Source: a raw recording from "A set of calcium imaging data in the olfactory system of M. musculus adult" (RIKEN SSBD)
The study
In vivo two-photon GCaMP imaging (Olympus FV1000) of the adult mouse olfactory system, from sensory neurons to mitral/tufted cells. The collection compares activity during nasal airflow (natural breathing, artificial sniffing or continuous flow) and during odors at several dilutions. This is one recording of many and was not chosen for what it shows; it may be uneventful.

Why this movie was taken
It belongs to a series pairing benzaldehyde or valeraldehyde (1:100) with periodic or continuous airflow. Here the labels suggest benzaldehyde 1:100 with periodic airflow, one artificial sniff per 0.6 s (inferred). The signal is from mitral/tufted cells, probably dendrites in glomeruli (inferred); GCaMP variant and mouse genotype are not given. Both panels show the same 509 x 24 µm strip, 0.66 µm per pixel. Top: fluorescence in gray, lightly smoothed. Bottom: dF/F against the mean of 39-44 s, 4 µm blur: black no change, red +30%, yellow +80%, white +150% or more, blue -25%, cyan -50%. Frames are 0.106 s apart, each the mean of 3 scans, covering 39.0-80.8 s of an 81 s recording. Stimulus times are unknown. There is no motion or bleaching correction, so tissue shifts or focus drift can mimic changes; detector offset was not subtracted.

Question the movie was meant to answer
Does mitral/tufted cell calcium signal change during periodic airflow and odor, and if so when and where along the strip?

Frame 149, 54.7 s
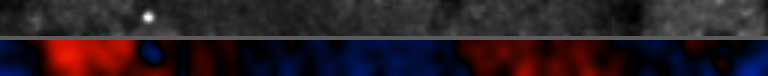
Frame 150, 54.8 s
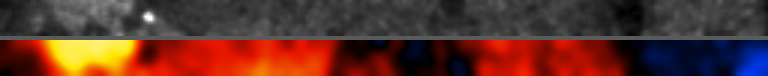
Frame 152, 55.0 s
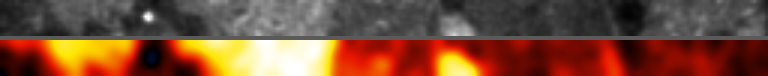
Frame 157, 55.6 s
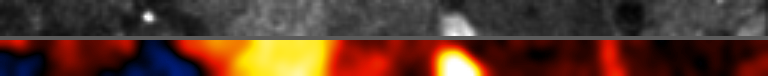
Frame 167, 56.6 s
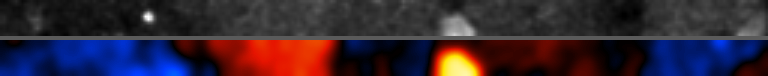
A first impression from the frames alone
The earliest-responding domain switches to a deficit of over 20 s and stops following air pulses. Frames: this domain rises first (54.7 s), exceeds +80%, gives no second volley, falls about 20% below reference by 59 s and stays there to the end. Its earlier 6% sniff ripple drops under 1% while neuropil beyond the gap still follows the pulses. Notes: all benzaldehyde recordings show the deficit, valeraldehyde does not. Inference: the first to start being the first to fail fits sensory depolarization block or loss of tonic glutamate input; lasting lateral inhibition is the alternative. Unlike the glomerulus before the gap, it does not recover within the movie, so recovery time may differ between glomeruli.

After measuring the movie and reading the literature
Early-responding glomerulus goes silent after one sniff
In all three benzaldehyde recordings of one patch of mouse olfactory bulb, an early-responding area answers the first odor sniff and then sits below its resting signal for about 25 seconds, whereas in all three valeraldehyde recordings it answers every odor sniff; the cause was not tested.

Seen: a glomerulus-sized patch of mitral/tufted dendrites (A) answers benzaldehyde once and then falls below rest, in 3 of 3 recordings. In movie 75 it rises 83%, decays with a 0.6 s time constant without a second peak, crosses rest at 55.7 s and stays 18-21% below reference to the end. Its sniff ripple falls from 6.1% to 0.6% in odor and under 0.2% afterwards, while tissue beyond the gap keeps 5-6% until the air apparently stops. Both periodic benzaldehyde movies lose the ripple, also in pixels above the signal floor; the continuous-air movie cannot test it. In 3 of 3 valeraldehyde movies A follows every odor sniff, although two show a short dip afterwards. All movies appear to show one field, so this is one domain.

Untested: the cause. Sensory terminals, glutamate and inhibition were not measured, and there was no dilution series or later recording.

Sensory block or adaptation is the leading inference (45%). A leads neighbour B by up to one frame in 3 of 3 benzaldehyde movies and in none of three valeraldehyde movies, and lags B slightly in clean air. An odor-specific lead suggests high sensitivity. Domain E starts with A, stops, and later bursts with each sniff in both periodic benzaldehyde movies, as release from block would predict.

Several results go against it. E does not burst in continuous-air benzaldehyde, so the count is 2 of 3. A never returns sniff-locked. Its partial rise in movie 73, to -2%, follows the air stop and is the size of the air-off rise in valeraldehyde. Losing air-driven input does not itself lower A, and nerve block in rats left spontaneous bulb firing unchanged.

Inhibition is therefore close behind (35%). A did not rise when B's drive fell at odor off, nor change with E's bursts, but A sits near its floor, which makes those tests weak. Loss of local tonic drive or an intrinsic change has 15%, artefact 5%. Movie 75 does show a 1.4 um shift and dimming of the bright body; these are smaller in 74 and 73, where A drops too. Blur, averaging and colour scaling cannot make an odor-specific drop, but they limit its size and timing.

The nearest paper opened, PMC11908152, shows sensitive glomeruli losing output at high concentration and credits inhibition. What remains as new is the one-volley response with a below-rest state that outlasts the odor by 20 s. The source paper could not be read and may plot this trace.

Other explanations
1) Lateral or intraglomerular inhibition, about 35%. FOR: PMC11908152 attributes the drop in output of sensitive mitral/tufted glomeruli to inhibition; C is also mildly negative; a check weakens pure loss of input. AGAINST: A does not rise when B falls 0.18-0.35 at odor off (A -0.005 to -0.022 in 3 of 3), nor change when E bursts (+0.003, +0.005) or when the burst ends (0.000, +0.002). Valeraldehyde drives B harder without suppressing A. These tests are weak because A is near its floor.
2) Loss of local tonic glutamate drive, or intrinsic after-hyperpolarization, about 15%. FOR: PMC8059884 finds suppressed tuft calcium nearly always with less glutamate. AGAINST the intrinsic form: about ten valeraldehyde volleys leave a dip that recovers in about 10 s, while one benzaldehyde volley leaves A down for 20 s after odor off.
3) Artefact, about 5%. The bright-body shift and dimming in 75 are compatible with slight movement. AGAINST: deficit equal in 74 with a smaller change; G's texture correlation stays 0.93-0.97 at 62-69 s in 3 of 3; B stays above reference; valeraldehyde movies lack it. The floor could explain missing ripple: level and ripple recover together in valeraldehyde 79 (-0.40:0.054 to -0.03:0.191). Above-floor pixels also lose it, but their residual may be calcium-independent background.
PROCESSING: the 4 um blur, 3-scan mean and colour scale cannot create an odor-specific domain-wide drop also seen in the gray panel. Offset makes colour dF/F too small, and display black subtraction may make the gray drop too large. The 0.106-s frame limits the lead to about one frame. The 39-81 s excerpt hides earlier history and later recovery.

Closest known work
Nearest opened: PMC11908152 (passages). Mitral/tufted glomeruli in awake mice; nearly half rise then fall with concentration, more so in sensitive ones, explained by inhibition. Same: sensitive units lose output at high strength. Left as new: one-volley response followed by a below-rest state outlasting odor by 20 s in one glomerulus-sized domain, odor-specific (3 of 3 against 0 of 3).
- PMC8059884 (passages): adapting and suppressive glutamate on tufts, more adaptation at high concentration; cites Lecoq 2009. No comparable lasting state in passages read.
- PMC4585128 (passages): 30-s odor reduces later glomerular responses for minutes, attributed to the periphery. Differs: test responses, not resting level.
- PMC6045664 (passage): Ano2 may limit sensory spikes through sodium-channel inactivation. Mechanism only.
- PMC5890244 (passages): strongest M72 ligand gives early stereotyped excitation; no lasting silence in passages read.
- PMC3166066 (passages): nerve block spares spontaneous bulb firing; counts against a simple version.
- PMC7335155 (abstract only): antagonism at sensory neurons.
Lecoq 2009 and Patterson 2013 were searched for, not found, not read.

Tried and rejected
Bleaching or drift as the main cause (odor-matched movies, G texture). General airflow loss (G follows pulses to about 72.8 s). Loss of air-driven input as whole cause (A rises at air stop after valeraldehyde). A as sole first responder (E ties). A always early in the cycle (lags B in clean air, 4 of 4). A's recovery in 73 as proof of release (same size as valeraldehyde's air-off rise). E's burst as general to benzaldehyde (absent in 73). Ripple loss as independent proof of lost input (level and ripple covary; above-floor pixels lose it too, but may be background). The a check onset of A in 77 (55.22 s) picked the second sniff; a check replaces it (54.64 s).

